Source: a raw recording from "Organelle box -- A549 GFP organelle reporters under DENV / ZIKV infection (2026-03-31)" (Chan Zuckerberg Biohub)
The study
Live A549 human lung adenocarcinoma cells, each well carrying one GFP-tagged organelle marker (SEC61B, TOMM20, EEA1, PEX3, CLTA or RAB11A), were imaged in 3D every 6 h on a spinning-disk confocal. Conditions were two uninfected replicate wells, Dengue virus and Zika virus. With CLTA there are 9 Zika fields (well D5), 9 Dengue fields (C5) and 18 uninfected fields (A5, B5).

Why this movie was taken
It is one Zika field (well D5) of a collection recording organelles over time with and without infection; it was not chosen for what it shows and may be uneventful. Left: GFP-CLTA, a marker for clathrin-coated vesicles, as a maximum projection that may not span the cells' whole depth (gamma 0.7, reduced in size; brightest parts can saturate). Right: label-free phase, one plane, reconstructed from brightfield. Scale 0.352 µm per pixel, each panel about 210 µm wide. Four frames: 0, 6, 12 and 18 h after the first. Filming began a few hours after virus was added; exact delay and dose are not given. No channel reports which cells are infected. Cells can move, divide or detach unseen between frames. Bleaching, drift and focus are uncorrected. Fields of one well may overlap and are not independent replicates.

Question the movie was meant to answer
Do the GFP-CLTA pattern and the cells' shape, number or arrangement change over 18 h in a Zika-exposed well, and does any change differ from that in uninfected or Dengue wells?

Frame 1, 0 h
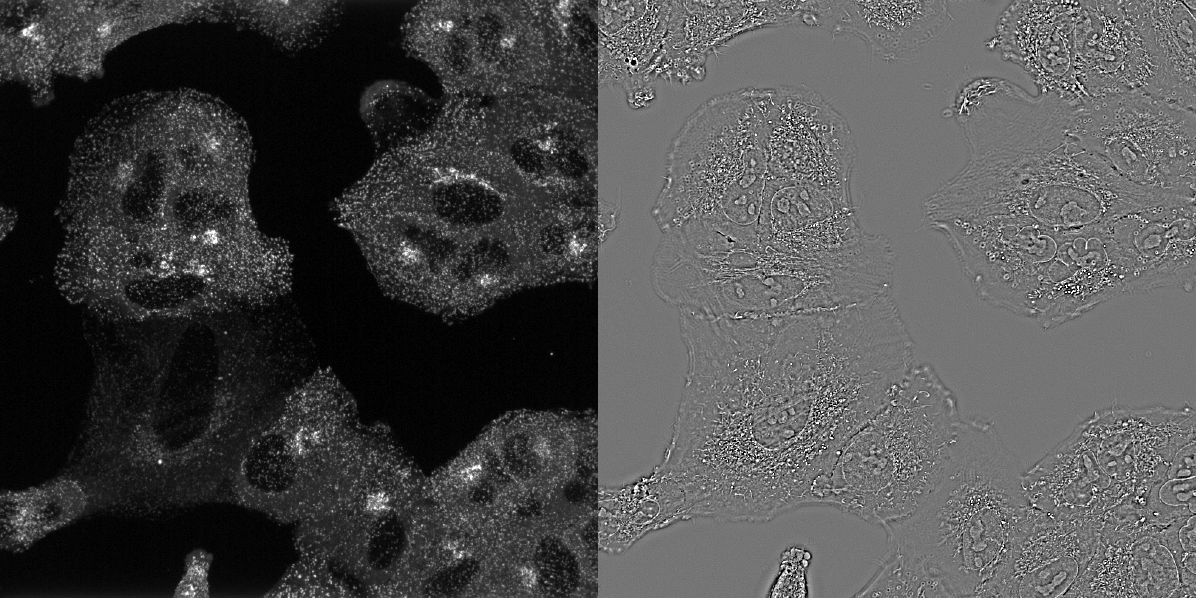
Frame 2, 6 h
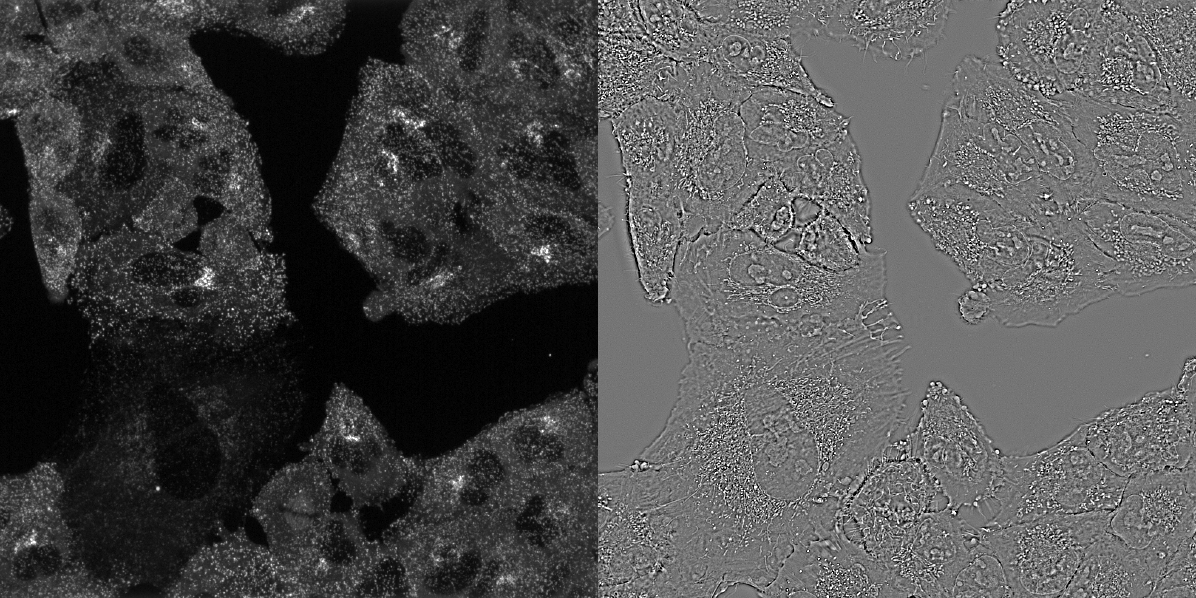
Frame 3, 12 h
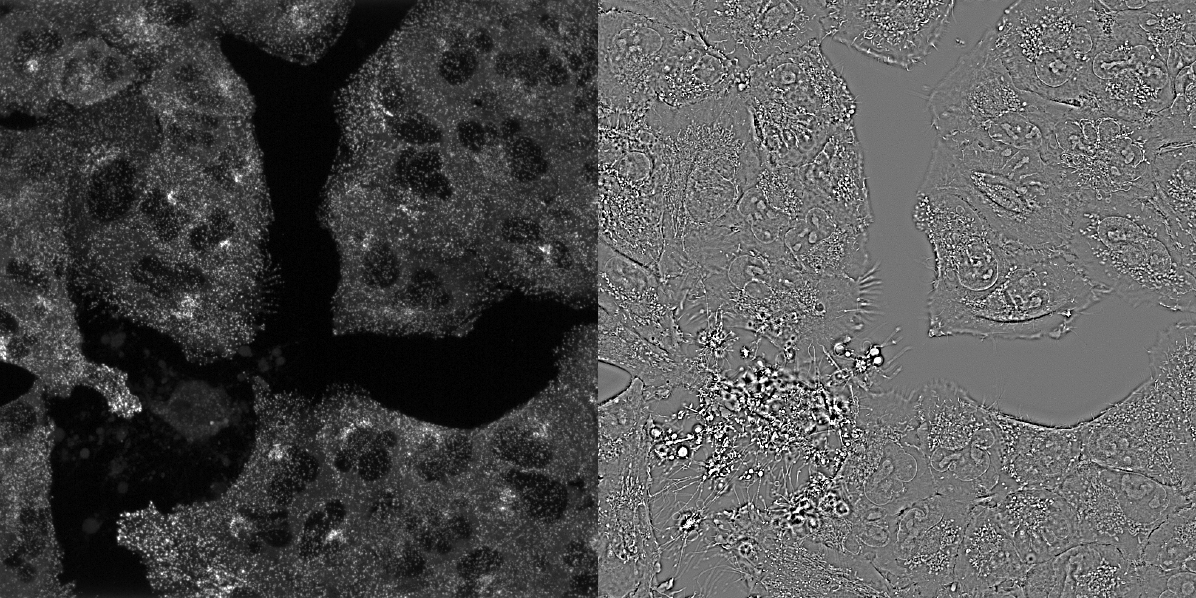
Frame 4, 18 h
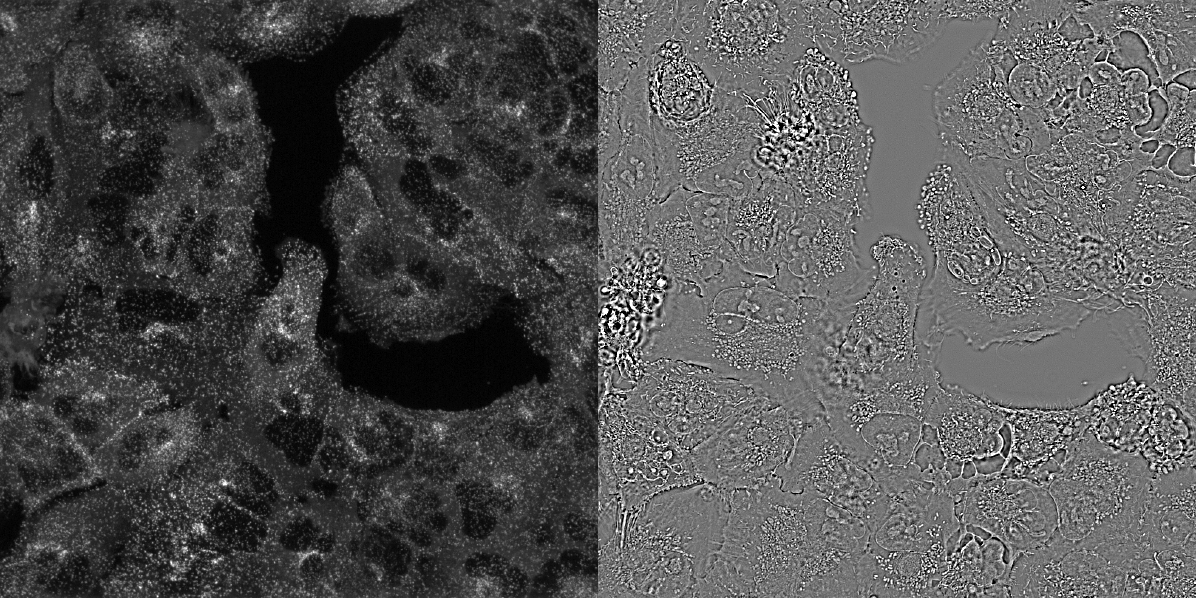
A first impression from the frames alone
Smooth-edged clefts or vacuoles appear where CLTA-bearing membrane persists. Phase shows curved, smooth-edged outlines near several borders at 18 h that were not evident at 12 h. GFP-CLTA remains across them, so they are not holes down to bare substrate. Fluid trapped under or between cells, loosening junctions or vacuoles could each fit, and published Zika vacuolation makes the last worth testing. Similar clefts were not evident in three uninfected comparison fields.

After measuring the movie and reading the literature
Large clear pockets appear in Zika-exposed lung cells
By the last time point, a few cells in this Zika-exposed field show large, smooth-walled, clear pockets pressed against nuclei; they resemble vacuoles already described for Zika and recur in one of two other Zika fields but in none of two uninfected fields, yet the two fields that have them are also the most crowded, so the cause is untested.

What could not be tested comes first: no channel marks infected cells, no ER or endosomal marker is in these movies, no z-stack was available, and no uninfected field matched the positive ones in density.

By 18 h a few cells in this Zika-exposed field show large pockets with smooth, sharp walls and almost featureless contents. They form three clusters: in the upper-right island, beneath the lower bay, and lower still. Thirteen outlined pockets cover about 433 µm², the largest 117 µm². None is evident in the upper-right area earlier.

The first reader's remark that CLTA remains across them is right with a qualification. GFP is above bare glass, but linear values are 0.33-0.73 of the surroundings, near the 0.42 over a nucleus, while puncta continue at lower density. A compartment excluding cytosol would look like this; so would fluid under a thin sheet. In a maximum projection the puncta could lie in another plane.

Shape favours vacuoles inside cells. Pockets curve round and indent lobed nuclei, with thin septa. The clearest evidence is two cells in ZIKV_7: a rounded one at 18 h with several chambers within one apparent cytoplasmic rim, and another at 12 h with large chambers over its nucleus. Some border pockets in the main field could still be intercellular fluid.

Clear pockets occur in 2 of 3 Zika fields, 0 of 2 uninfected and 0 of 1 Dengue field, where look-alikes are rounded or dying cells. A classifier gives 0.34 and 0.38 % of cell area in held-out ZIKV_7 at 12 and 18 h; background reaches 0.21 % in uninfected and 0.20 % in Dengue fields, and ZIKV_4 gives 0.25 % at 12 h but 0 at 18 h. Three simpler detectors failed. Importantly, the three field-frames with clear pockets are the three most cell-covered of all 24. Association with Zika is therefore suggestive, confounded with crowding and time, and rests on one well whose fields may overlap.

The best reading is the vacuolation already described for Zika, in which ER-derived vacuoles accompany paraptosis-like death. The 2017 original would not open; the nearest paper opened reports it in myoblasts at 48 h, and others describe it in HeLa cells, fibroblasts, astrocytes and neural progenitors. Passages returned from three A549 Zika papers gave no vacuole result, which does not show that none exists. What might be new is only cell line, live timing and CLTA pattern. SEC61B, EEA1 and RAB11A fields of this experiment, the z-stacks and density-matched controls are the deciding tests.

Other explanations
1) Fluid trapped between or under cells as the sheet closes (about 20 % for most pockets; likely for some border ones). For: pockets along borders, polygonal shapes meeting at septa, layer closing (cell area 0.64 to 0.92), and the density ordering. Against: pockets within one cell's apparent rim in ZIKV_7, nuclear indentation. The uninfected fields show thin border seams but no wide smooth pockets; being less dense, they do not refute this. 2) Crowding or general stress vacuoles unrelated to Zika, including uptake of dead-cell debris (about 20 %): debris is present from 12 h and density is confounded. 3) Cell-in-cell (entosis) vacuole (about 10 %): the rounded ZIKV_7 cell could be read so; multiple septate pockets fit less well. 4) Macropinosome-type (methuosis) or endolysosomal rather than ER origin (about 30-40 % if intracellular): not separable here; rim GFP is 0.68-1.07 of surroundings, giving no sign of a strong clathrin coat but no origin either. 5) Reconstruction, focus or projection effect (under 5 % for the pockets themselves): sharp local rims with matching dim GFP. Projection could, however, create the impression of CLTA lying on them.

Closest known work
Nearest opened: PMC7508361 (passages): strong vacuolation and paraptosis-like death in Zika-infected human myoblasts at 48 h, by electron microscopy. Same: Zika and cytoplasmic vacuoles. Differs: cell type, later time, infection verified there and not here. PMC6971992 (review, passages opened): describes time-lapse and electron microscopy of extensive ER-derived vacuoles ending in paraptosis-like death, the 2017 result of Monel et al. (EMBO J, PMC5470047), which I could not open. PMC9555206 (passages opened): says that work used HeLa, foreskin fibroblasts and astrocytes; itself reports vacuoles in Zika-infected neural progenitors, more at 72 h. PMC9431523 (passages opened): Zika cytopathic effect in A549 by impedance and low-power pictures; no vacuole match in the returned passages. PMC7290589 (opened) and PMC5850379 (opened): Zika in A549; no vacuole result in the returned passages. PMC11542918 (opened, searched words absent; abstract: giant vacuole by a macropinocytosis-like process, no virus). PMC9267113 (abstract only): drug-treated A549 study of macropinosome-derived vacuoles. Left as possibly new: only the A549 setting, the live label-free timing and the CLTA pattern.

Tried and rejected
Three rule-based detectors of smooth rimmed pockets failed: two returned zero even on visible pockets; the third marked mostly other structures, including 60 µm² in uninfected A5 at 18 h against 11 µm² in the main field, and its pocket counts are not used (its cell-area column is). The random forest was trained on main frame 4 plus negatives from uninfected B5 frame 4. It finds the ZIKV_7 pockets but also debris and dying cells. Full results against: ZIKV_4 0.06, 0.07, 0.25, 0 %; Dengue 0.05, 0.16, 0, 0.20 %; uninfected B5 0, 0.21, 0.05, 0.03 %; uninfected A5 0, 0.18, 0.04, 0 %. The ZIKV_4 calls at 12 h were not inspected closely. ZIKV_7's 0.34-0.38 % is thus less than twice the highest background. Edge matching for overlap between Zika fields was inconclusive, so they may not be fully separate.

